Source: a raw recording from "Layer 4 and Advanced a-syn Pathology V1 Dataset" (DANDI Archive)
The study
Alpha-synuclein preformed fibrils, which seed Lewy-like aggregates, were injected into mouse primary visual cortex (V1). Neuronal calcium was then imaged in vivo, in layer 4 at 3-6 months after injection and in other mice at an advanced stage.

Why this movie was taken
It is one of many runs collected to follow V1 activity; it was not chosen for what it shows. Live Scnn1a-Cre:GCaMP8s mouse 1095, V1, 4 months after injection; the file does not say whether it got fibrils or was a control. Two-photon imaging of GCaMP8s, mainly in layer 4 excitatory neurons, brighter when they fire; aggregates are not labelled. Left: fluorescence, fixed contrast. Right: same field, dF/F against each pixel's 30th percentile, black 0% to white +117%; fine speckle is noise, embossed edges are motion. The run is labelled DG, read as drifting gratings; stimulus times are not stored. The clip covers 59.6 s in 150 frames, an excerpt of a longer run, each averaging 4 raw frames (10 Hz), so fast events are blurred. Frames were rigidly aligned (shifts up to 6 px); bleaching was not corrected. Scale and depth are not recorded; the view may be rotated or mirrored.

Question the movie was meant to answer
Which labelled cells change in brightness during the run, when, and how are those changes distributed across the field?

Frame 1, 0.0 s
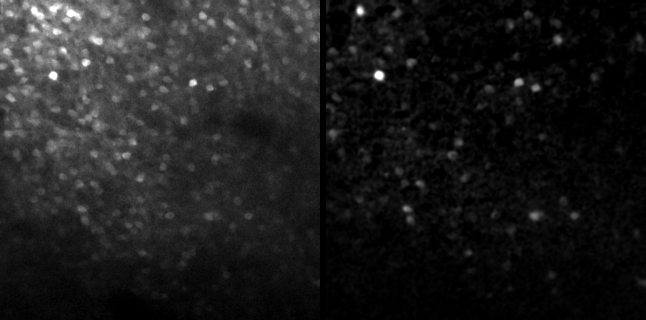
The neurons here are mainly layer 4 excitatory cells of mouse V1, a main target of visual input from the thalamus. Intracortical excitation amplifies that tuned input (PMC5199194), although direct contacts between layer 4 pyramidal cells were found to be sparse in adult V1 slices (PMC6744474); inhibitory cells, unlabelled here, normally limit how many fire. A spike opens voltage-gated calcium channels; GCaMP8s binds the incoming calcium and brightens within milliseconds, then fades over a few hundred milliseconds or more as calcium is cleared. GCaMP8s can report even single spikes (PMC10060165), but each frame averages about 0.4 s, so a soma that is bright over several frames probably fired a burst or kept spiking. The run asks which cells respond, probably to drifting gratings, and whether they act together. Fibril-seeded pathology could alter this balance, but this animal's treatment is unknown.

At this moment activity is sparse. One soma in the densely labelled region is strongly active, its dF/F near the top of the range, and another is bright near the field's edge. A few dozen scattered cells show weaker rises among many near baseline, with active and quiet cells intermixed. Some somata look ring-like, as expected when the indicator is kept out of the nucleus. Resting fluorescence falls off across the field, probably from uneven expression, a tilted imaging plane or light loss under vessels, so silence in the dim region is less certain.

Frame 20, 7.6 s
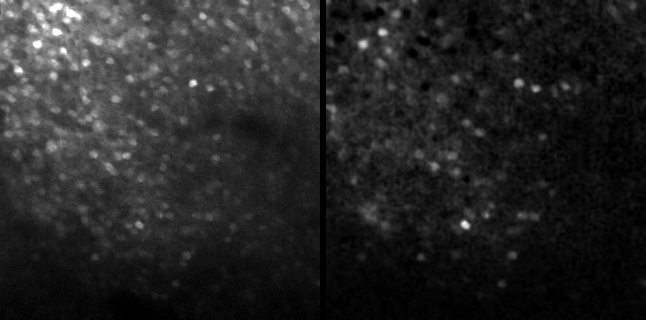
Activity passes between cells rather than rising across the population together. The soma that dominated at the start fades to a weak signal within about 2.4 s, consistent with a burst ending and calcium being cleared. As it fades, a nearby soma peaks near 2.8 s, then declines over several seconds. Two neighbouring cells farther away stay elevated throughout but lead in turn: one is strongest near 0.4 s, the other near 3.6 s, so they probably keep firing rather than showing one slow decay. By 7.6 s other somata lead: two in the densely labelled region, and one in the dimmer region that was already weakly active at 4 s. Cells tuned to different orientations could produce this turnover, but so could spontaneous activity.

The diffuse signal between somata is low from 0.8 to 2.0 s, high from 2.8 to 4.4 s, low again at 4.8-5.6 s and high from 6.0 s, peaking at 7.6 s. The two lows begin 4 s apart, so shared dendritic and axonal activity may be following a regular stimulus. Cell-sized dark spots at 7.6 s are probably quiet somata outlined by brighter neuropil, although a slight focal shift cannot be excluded.

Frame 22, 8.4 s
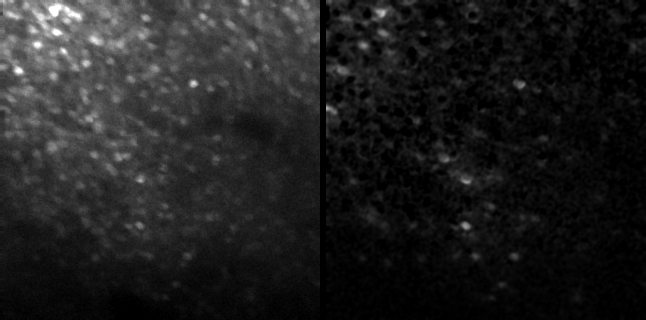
Population activity recedes over these 0.8 s, leaving fewer cells elevated. The diffuse signal between somata falls by about half in the dense region by 8.0 s, along with many weakly active cells, as if shared input to the local dendrites and axons had briefly ebbed. The cell leading in the dim region stays elevated but weakens, and so do the two dense-region leaders. Two neighbouring cells farther up the field fade unequally: by 8.4 s one is still weakly visible while its partner is nearly at baseline, so being close together does not make them fire together.

By 8.4 s a soma between the dense and dim regions, unremarkable earlier, stands out in raw fluorescence too. It may have begun firing, but its crescent-shaped dF/F means tissue movement could have contributed.

The cell-sized dark spots have multiplied and somata look smeared, so the brain has moved or the focus has shifted, and part of the general fall may also be motion. The animal may have moved, but its behaviour is not recorded here.

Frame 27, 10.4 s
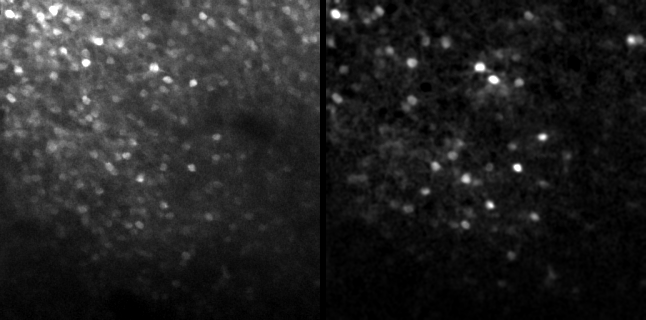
A new group of neurons is recruited one after another over about 2 s, replacing the lull. The soma between the dense and dim regions, a crescent at 8.4 s, becomes a full bright disc by 8.8 s and then slowly weakens, so it was indeed firing and motion only distorted its outline. A cell in the dimmer region rises at 9.2 s and a second by 9.6 s, and both stay bright, which suggests continued spiking. Two adjacent somata farther up the field then climb steeply, one leading at 10.0 s and its partner catching up by 10.4 s, with a faint diffuse glow beside them, perhaps from active dendrites and axons.

The active cells lie scattered among quiet ones, as expected from mouse V1's intermixed orientation preferences. A new grating could have recruited them, but onsets spread over more than a second also fit spontaneous activity. Somata look rounder and dark spots are fewer, so the tissue has probably settled; some weaker rises may be cells returning to focus.

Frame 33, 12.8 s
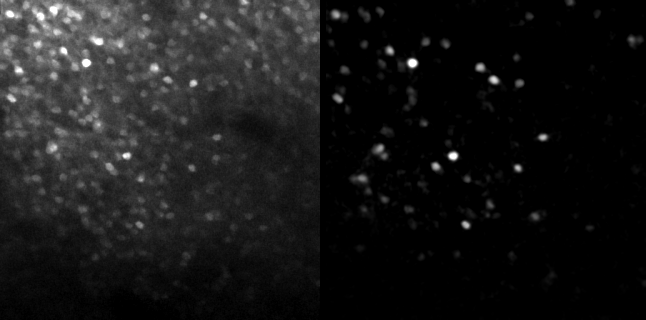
The recruitment shifts to another set of neurons, while the earlier group winds down at different rates. A soma in the dense region, modestly active at 10.4 s, reaches the top of the range within 0.8 s and stays there, so it probably keeps firing. A faint strand runs from it toward a weaker cell, perhaps an active dendrite. A small cluster rises gradually from 11.2 s, but another soma nearer the dim region jumps at 12.0 s and holds. The adjacent pair separates again, the later-starting cell fading faster, and several dim-region cells decline, as expected when spiking slows and calcium is cleared.

Between 12.4 and 12.8 s fluorescence drops by about 12% almost everywhere, while the leading somata remain bright and round. The loss is the same fraction in bright and dim areas, so it is not stray background light being switched off. Similar falls began at 0.8 and 4.8 s, though none came at 8.8 s, so these falls sit on a 4 s spacing. That suits shared neuropil input ebbing with a regular grating cycle; neuropil in mouse V1 follows gratings more reliably than somata do (PMC5519560). A change in excitation light remains possible.

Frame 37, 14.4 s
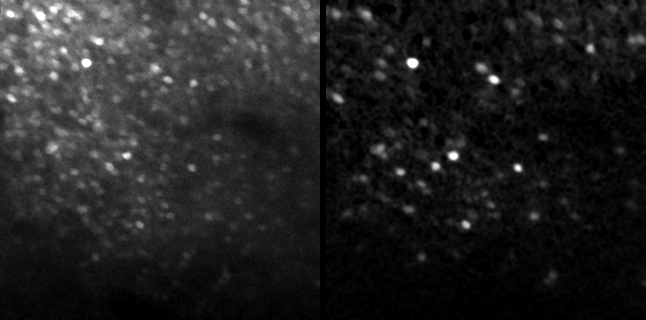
A few neurons stay active through the diffuse low, while others fade and new ones join. The dense-region soma has now held the top of the range for about 3 s, longer than one burst's calcium should take to clear, so it probably keeps firing. In the adjacent pair, the cell that started first strengthens by 14.4 s while the later-starting one weakens, widening their split. One dense-region soma and a dim-region cell that were bright at 12.8 s fade even as the background rises, so their declines are probably real.

The diffuse signal stays low until 13.6 s, then returns across most of the labelled field by 14.0 s. In that step a soma near the small cluster jumps from near baseline and holds, while another, far across the field, had already been climbing from about 13.6 s. The low thus lasted 1.2 s, much like the earlier one from 4.8 s, which suits renewed shared input at a new grating, though arousal could also contribute. Somata are sharp when the signal returns at 14.0 s and blur only at 14.4 s, when dark cell-sized spots reappear, so movement does not explain the return itself.

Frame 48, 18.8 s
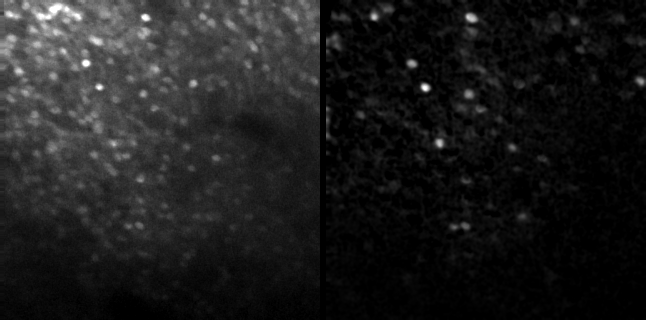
Activity passes to a new set of neurons, with the main switch between 16.0 and 16.8 s. The small cluster and the leading dim-region cell fade first, over about 2 s, as expected when spiking slows and calcium is cleared. Two somata near baseline at 16.0 s are then bright and round by 16.8 s. One, beside the long-active dense-region soma, stays high to 18.8 s, while the other fades. The long-active soma weakens gradually from about 16.8 s, so its sustained firing is probably ending. The adjacent pair reverses order: the cell that started first drops faster by 16.0 s, leaving its partner ahead until both fade, which argues against a fixed shared drive.

Onsets remain staggered: a soma near the field edge climbs from 16.8 s, and one near the former cluster rises sharply between 18.0 and 18.8 s. A changed grating could select these cells, but so could spontaneous activity. The diffuse signal does not fall near 16.8 s as it did near 12.8 s, so the shared low skips this turn. Streaked background from 16.8 s, and clearly blurred somata from 18.0 s, show tissue movement, so some weaker appearances and losses may be focal shifts.

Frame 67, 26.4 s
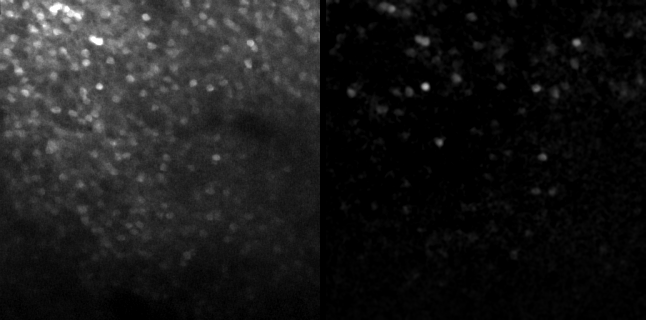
Activity moves to a soma near the field's edge, sinks almost completely, and then two earlier leaders return. The soma that led at 18.8 s fades while another farther down the dense region peaks at 19.2 s and the edge soma leads from 19.6 to 20.4 s, although blur makes its first peak less certain. From 20.8 to 22.0 s the whole field dims, to its lowest level so far, and almost no soma stands out. The old leader then surges from near baseline to strong within 0.4 s, by 22.8 s, probably with renewed spiking, and the soma farther down returns with it, so the two may share input or tuning. The neighbour that was bright with the leader at 18.8 s does not recover, again showing that proximity does not dictate firing.

Two touching somata brighten at 24.0 s, peak near 24.4 s and weaken by 26.4 s. By then several scattered cells have also risen. A repeated grating could recall the same cells, but so could spontaneous activity.

The shared falls begin at 20.8 and 24.8 s, again 4 s apart, while somata look sharp. A focal shift is therefore unlikely, and a shared neuropil rhythm following the gratings is more plausible.

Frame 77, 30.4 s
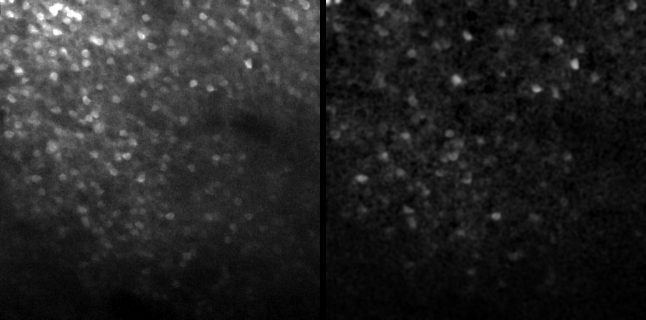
Firing hands over again, from a few sustained cells to one brief, strong responder and then to a broader, weaker set. The long-leading dense-region soma stays bright to 28.4 s, drops sharply by 29.2 s and is lost in the background by 30.4 s, as expected when spiking stops and calcium is cleared. The touching pair fades over the same period. Another dense-region soma rises and falls within about 2 s, peaking near 27.6 s.

A soma across the field, only weakly active before, jumps to about 100% dF/F at 29.2 s, while almost everything else dips. It brightens in raw fluorescence too, so it probably fired a strong burst. It peaks at 29.6 s and has weakened by 30.4 s.

The shared dip at 28.8-29.2 s again begins 4 s after the previous one. The diffuse signal returns from 29.6 s, and many scattered somata are modestly raised by 30.4 s, when the field is brighter than at any time since the start of this interval. Somata stay sharp, so the dark cell-sized spots are probably quiet cells outlined by active neuropil, and a new grating or arousal is a likelier cause than movement. One soma, dimmed since 27.2 s, clearly brightens again, probably with renewed spiking.

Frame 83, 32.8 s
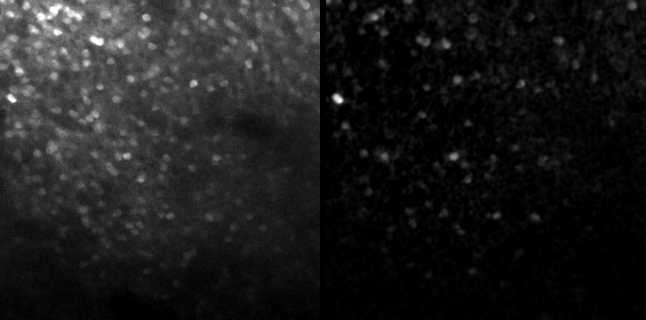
Firing narrows from many weakly active neurons to a few strong ones with different time courses. One dense-region soma jumps within 0.4 s, by 30.8 s, stays bright to 32.0 s and then weakens, which suggests about a second of sustained spiking. Another peaks near 31.2 s and has largely faded by 32.0 s, closer to a single burst followed by calcium clearance. A soma at the field's edge, only faint until 31.6 s, is bright by 32.0 s and is the strongest cell by 32.8 s, at about 90% dF/F. It brightens in raw fluorescence too, so its firing is probably still building.

Several cells that led at 30.4 s decline meanwhile. The staggered onsets among quiet neighbours again fit either differently tuned cells or spontaneous activity.

The diffuse signal falls by 31.2 s, partly returns at 32.4 s and drops again. The streaked background at 32.4 s suggests tissue movement, so that brief return is weak evidence for shared input.

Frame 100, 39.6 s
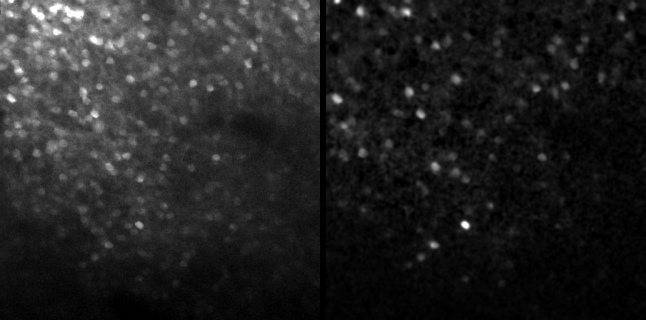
Firing passes from one long-active neuron to a new group, mostly after 37.2 s. The edge soma stays the strongest cell through 36.0 s, so it probably kept spiking for several seconds. It weakens by 37.2 s, then partly recovers by 39.6 s. Two close neighbours between the dense and dim regions overlap with opposite trends: the second jumps at 34.4 s and then fades, while the first, already active, strengthens to a peak near 36.0 s. Both are largely lost by 39.6 s. Two somata far across the field also strengthen together at 34.4-35.2 s.

A dim-region soma rises sharply by 38.4 s and is near the top of the range from 38.8 s to 39.6 s, brightening in raw fluorescence too, which suggests strong, continuing firing. Weaker cells near it rise as well, perhaps through shared input. Several dense-region somata follow by 39.6 s.

The diffuse signal is low almost everywhere at 33.2-34.0 s and briefly at 36.8 s, but at 38.0 s mainly in the dense region, about 11% down while the dim region is unchanged; this is fading by 38.4 s. That patchy loss is hard to explain by a uniform light change; local neuropil activity or a focal tilt could produce it. Streaking at 37.2 s suggests movement.

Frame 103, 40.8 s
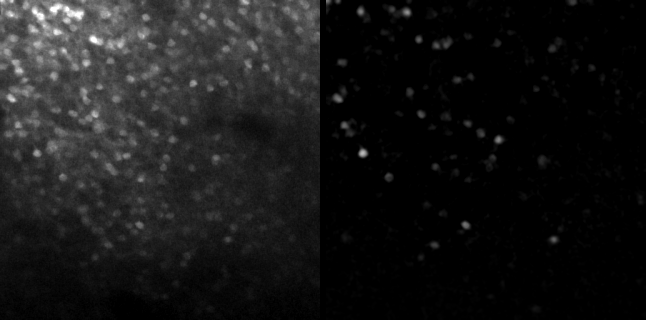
Firing moves from the dim-region leader to a soma in the dense region. The old leader weakens at each step after 39.6 s, as expected when spiking slows and calcium is cleared, and several dense-region cells decline with it. The new leader, modest at 39.6 s, climbs close to the top of the range by 40.4 s and brightens in raw fluorescence too, so it probably fired a strong burst. A short strand from its edge may be a proximal dendrite carrying calcium from backpropagating spikes.

Other onsets are staggered: one dense-region soma jumps by 40.0 s, and a neighbour of the leader appears at 40.4 s as a ring, consistent with calcium signal in cytoplasm around an unlabelled nucleus.

At 40.8 s the diffuse signal vanishes almost everywhere in one step while somata stay sharp. The field loses about 7% in bright and dim areas alike, and the fall lands on the 4 s rhythm of the earlier lows, so shared input ebbing with the gratings is likelier than a focal change. The new leader loses about a third of its dF/F in that step, more than the shared fall accounts for, so its firing is probably already slowing. Two cells strengthen against the fall, one bordering the dim region and one within it, so their firing is probably real.

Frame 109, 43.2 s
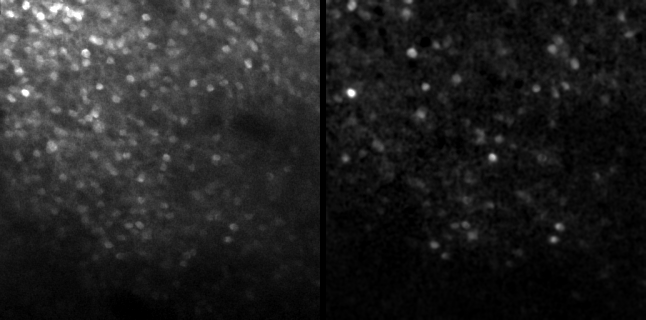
Firing passes to a scattered new group whose members start at different times. The old leader fades steadily from 40.8 s and is nearly lost by 43.2 s, consistent with spiking slowing and calcium being cleared. A dense-region soma and one far across the field jump at 41.6 s, and both have weakened by 43.2 s. Another dense-region soma goes from weak at 42.0 s to strong at 42.4 s, then holds near the top of the range and brightens in raw fluorescence too, so it probably keeps spiking. A soma bordering the dim region instead climbs over about 1.6 s, as if its firing built gradually.

In the dim region, a fading cell recovers from 42.4 s as its neighbour joins, perhaps through shared input or tuning.

Diffuse signal is almost absent at 42.4 s while these leaders strengthen, so their rises are not background. It returns by 43.2 s with somata sharp, so renewed neuropil activity is a likelier cause than refocusing, and the dark cell-sized spots are probably quiet somata within it. Streaking at 41.6 s suggests movement then.

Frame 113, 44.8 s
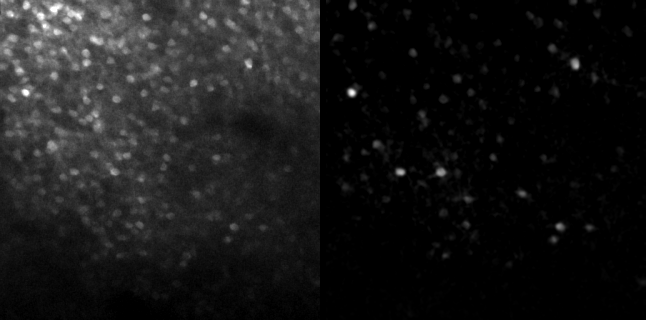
Firing shifts to newly recruited neurons while one leader persists. The dense-region soma that jumped at 42.4 s stays strong throughout, so it has probably kept spiking for over 2 s. The slowly recruited soma bordering the dim region instead fades steadily from 43.2 s, and another dense-region cell declines after 43.6 s, as expected when spiking slows and calcium is cleared.

Replacements start in sequence. A soma within the dim region rises at 44.0 s, peaks near 44.4 s and then weakens slightly. A dense-region soma and one far across the field rise at 44.4 s and strengthen by 44.8 s. Another dense-region cell jumps from near baseline in the last step, with a faint strand that may be a dendrite.

Diffuse signal collapses at 44.8 s, 4 s after the fall at 40.8 s and with somata sharp, which fits the shared rhythm rather than a focal change; a change in excitation light is still possible. The late rises oppose this fall and are probably real. One cell of the dim-region pair also strengthens as its partner weakens, so any shared input does not fix their firing. Streaking at 44.0 s suggests movement.

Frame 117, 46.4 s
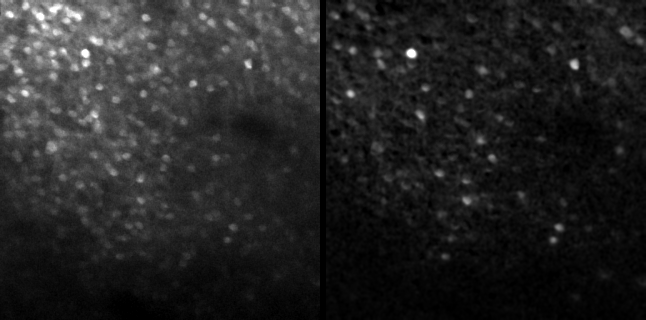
Firing passes to a new dense-region neuron while the previous group winds down. This soma is near baseline at 45.2 s, jumps by 45.6 s and holds the top of the range from 46.0 s. It brightens in raw fluorescence too, so it probably fired strongly and kept spiking. A soma directly beside it changes little, again showing how selective recruitment is.

The dense-region soma that led at 44.8 s weakens in successive frames. Two others that were bright with it drop quickly by 45.2 s, and one is lost by 46.4 s, as expected when spiking slows and calcium is cleared. The cell far across the field instead peaks around 45.2-45.6 s and then declines only modestly. In the dim-region pair, the stronger cell weakens until the two nearly match.

The new leader starts while diffuse signal is still low, so its onset is not background. That signal returns by 46.0 s, perhaps with shared input, but streaking and a large alignment shift at 46.4 s indicate tissue movement, making the weak late rises uncertain.

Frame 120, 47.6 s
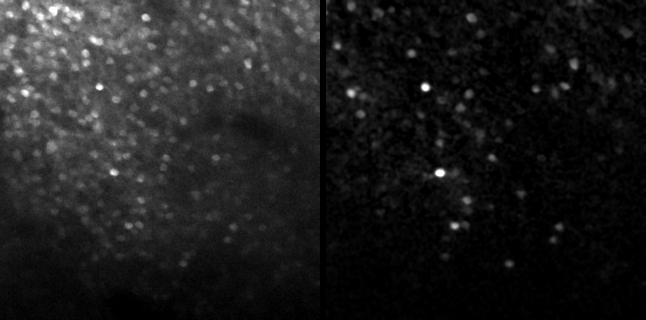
Firing passes from one dense-region leader to two others that start about 0.4 s apart. The old leader weakens from 46.8 s and is faint by 47.6 s, a decline of about a second that fits spiking stopping and calcium being cleared. As it fades, a nearby soma goes from weak to strong by 46.8 s. A second soma, nearer the dim region, jumps only by 47.2 s after slightly dimming. Both hold the top of the range to 47.6 s and brighten in raw fluorescence too, so they probably keep spiking. Faint signal flanks the second soma on both sides, perhaps calcium in its proximal dendrites or in adjacent neuropil.

Smaller recruits follow at 47.2 s: a soma farther down the dense region, joined weakly by its neighbour, and several scattered cells, while the far-field cell and the dim-region pair decline. A new grating or spontaneous activity fits equally.

Mottled background at 46.8 s suggests lingering tissue movement. Diffuse signal then falls by 47.6 s while the two leaders persist, so their activity is not background.

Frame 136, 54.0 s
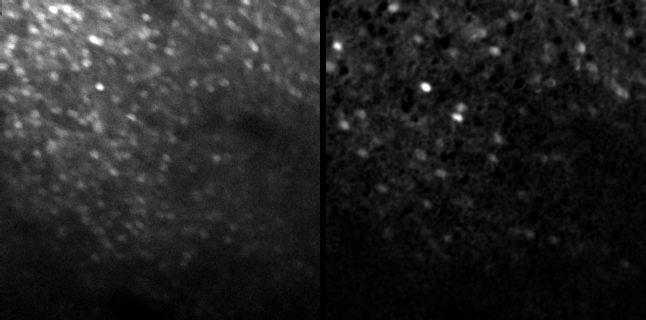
One of the two leaders keeps firing while activity around it turns over. That soma stays bright through 52.0 s, with a lesser dip at 49.2 s and a deeper one at 52.8 s, and is near the top of the range at 54.0 s, so it has probably spiked repeatedly for about 7 s. Its co-leader, nearer the dim region, weakens by 48.8 s, lingers at moderate strength to 52.0 s and is faint by 54.0 s, so their near-joint start did not predict a shared duration.

Replacements are staggered. A dense-region soma peaks near 48.4 s and is lost by 50.8 s, when another leads the field. A neighbour of this second cell, weak at 50.8 s, strengthens by 52.0 s and slightly outshines it from then until 52.8 s. A far-field soma is prominent from 49.6 to 52.0 s.

Diffuse signal nearly vanishes at 48.8 and 52.8 s, again 4 s apart, so the shared rhythm persists. The sustained leader's dips fall close to these lows but exceed them, so its firing may also slacken with the cycle. At 54.0 s a dense-region soma newly brightens, also in raw fluorescence; it was already weakly active at 53.2 s, although elongated somata and dark spots mean tissue movement may distort its apparent strength.

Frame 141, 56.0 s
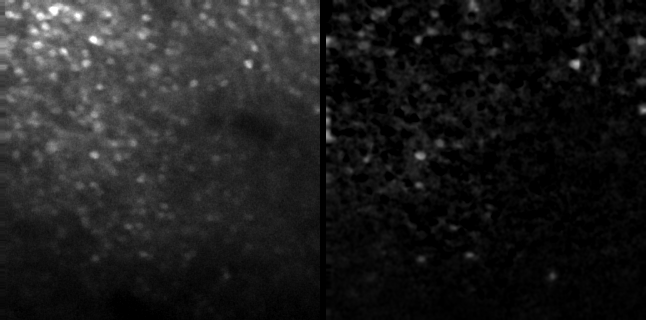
Firing passes briefly to two nearby somata, then activity thins across the population. The long-active dense-region soma stays near the top of the range through 54.8 s, then fades over about a second, as expected when spiking slows and calcium is cleared. The soma that newly brightened at 54.0 s, nearer the dim region, is still clear at 54.4 s, when cells look rounder, so its onset was probably real firing; it declines at every step from then on. Of the two recruits, both strong by 54.4 s, one is still bright at 55.6 s after its partner has weakened.

Both are lost within the next 0.4 s. That abrupt step comes as somata are smeared and dark spots are widespread, so tissue movement or a focal change probably adds to the decline. A far-field soma brightens at 56.0 s against this fall, in raw fluorescence too, and may have begun firing, but refocusing is possible. A weaker cell nearer the dim region, visible from 55.2 s, persists, suggesting activity is not wholly silenced.

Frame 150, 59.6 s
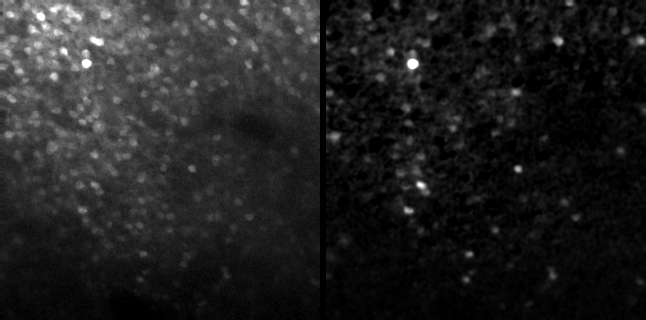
Firing rebuilds after the motion-linked lull, led by one dense-region soma. Somata are smeared and diffuse signal nearly vanishes at 56.8 s. By 57.2 s cells look round again but the diffuse signal is still low, so smearing does not explain the low; it falls 4 s after the one at 52.8 s and fits the recurring ebb in shared input. The far-field soma seen at 56.0 s stays visible through this drop and fades by 58.4 s, which supports real firing.

The new leader appears at 57.6 s, strengthens by 58.4 s while the background is still modest, and tops the range from 58.8 to 59.6 s. It brightens in raw fluorescence too, so it probably keeps spiking, while the soma touching it rises only weakly. Farther down the dense region, a touching pair builds more gradually, one cell stronger. A soma bordering the dim region peaks near 58.0 s and then weakens, while another far-field cell is bright by 59.2 s.

Diffuse signal returns by 59.6 s, by a similar fraction in the dense and dim regions and after these onsets. The excerpt ends as it began, with sparse, intermixed activity.

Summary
Layer 4 excitatory neurons receive thalamic visual input, which intracortical excitation amplifies (PMC5199194), while inhibition normally keeps the active set small. GCaMP8s reports their spike-driven calcium. Throughout the movie, a few strongly active somata sat among many near baseline, and the leaders kept changing. One dense-region soma dominated at 0 s and faded within about 2.4 s. The broadest recruitment came at 8.8-12.8 s and included a dense-region soma that stayed bright until about 17 s. Further handovers came at 16-18.8, 19.6, 22.8, 29.2 and 32-36 s, and then in quick succession at 38-47.6 s. Some cells were bright for about a second. One stayed active for about 7 s, probably with repeated spiking (47-54 s). Activity thinned at 56-56.8 s, partly because tissue moved, and then rebuilt by 59.6 s. Beneath this turnover the whole field dimmed by about 8-15% in 13 of 15 successive 4 s cycles, usually for about a second. This probably reflects neuropil following a 4 s grating cycle. No lasting population-wide rise appeared.

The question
The movie answers most of this. Scattered somata brighten at different times, mostly intermixed with quiet neighbours. Strong examples occur in the dense region (0.0, 14.4, 46.4 and 59.6 s), at the field's edge (32.8 s) and in or beside the dim region (14.4, 39.6 and 59.6 s). Several brighten while diffuse signal is low (12.8, 42.4 and 45.6 s), so background does not explain them. Weak changes are less certain, especially during movement (8.4, 19.6 and 56.0 s). The dim region's sparseness may reflect poorer signal. The diffuse signal is distributed differently: it rises and falls nearly field-wide, by a similar fraction in bright and dim areas. Its 4 s rhythm points to stimulus locking of the population, but single-cell onsets follow that rhythm only weakly. Without stimulus times or treatment identity, the movie cannot establish tuning or an effect of fibrils.

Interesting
1. The 4 s rhythm is the field's strongest period. It also appears in other grating runs, clearly in two and weakly in two, but not in a spontaneous run from this mouse a month earlier. Neuropil following gratings is likely, as its responses are more reliable than those of somata (PMC5519560). The falls scale with fluorescence, which excludes constant stray light but not a change in excitation light. Stimulus times, and a run with the monitor covered, would test this.

2. The dense-region soma leading at 14.4 s leads again at 59.6 s, when a soma bordering the dim region is also bright both times. Their traces correlate across the clip (r about 0.8), but this rests on two episodes. They may share tuning or belong to a recurring ensemble. Correlations across the full run, with stimulus times and shuffled controls, would test this.

3. That same dense-region soma touches the 46.4 s leader, yet each is strong while the other is weak (46.4 and 59.6 s). Different inputs or tuning seem likelier than direct competition, because they show only a weak negative correlation overall. Tuning curves would distinguish shared from opposed preferences; single-cell optogenetic stimulation could test suppression.

4. Bright periods range from about one to seven seconds. Sustained spiking is likely in the longest, but slower calcium clearance in particular cells is possible, and display clipping hides fluctuations at the peak. Unclipped traces and simultaneous electrical recording would separate these, followed by comparison of fibril-injected and control mice.

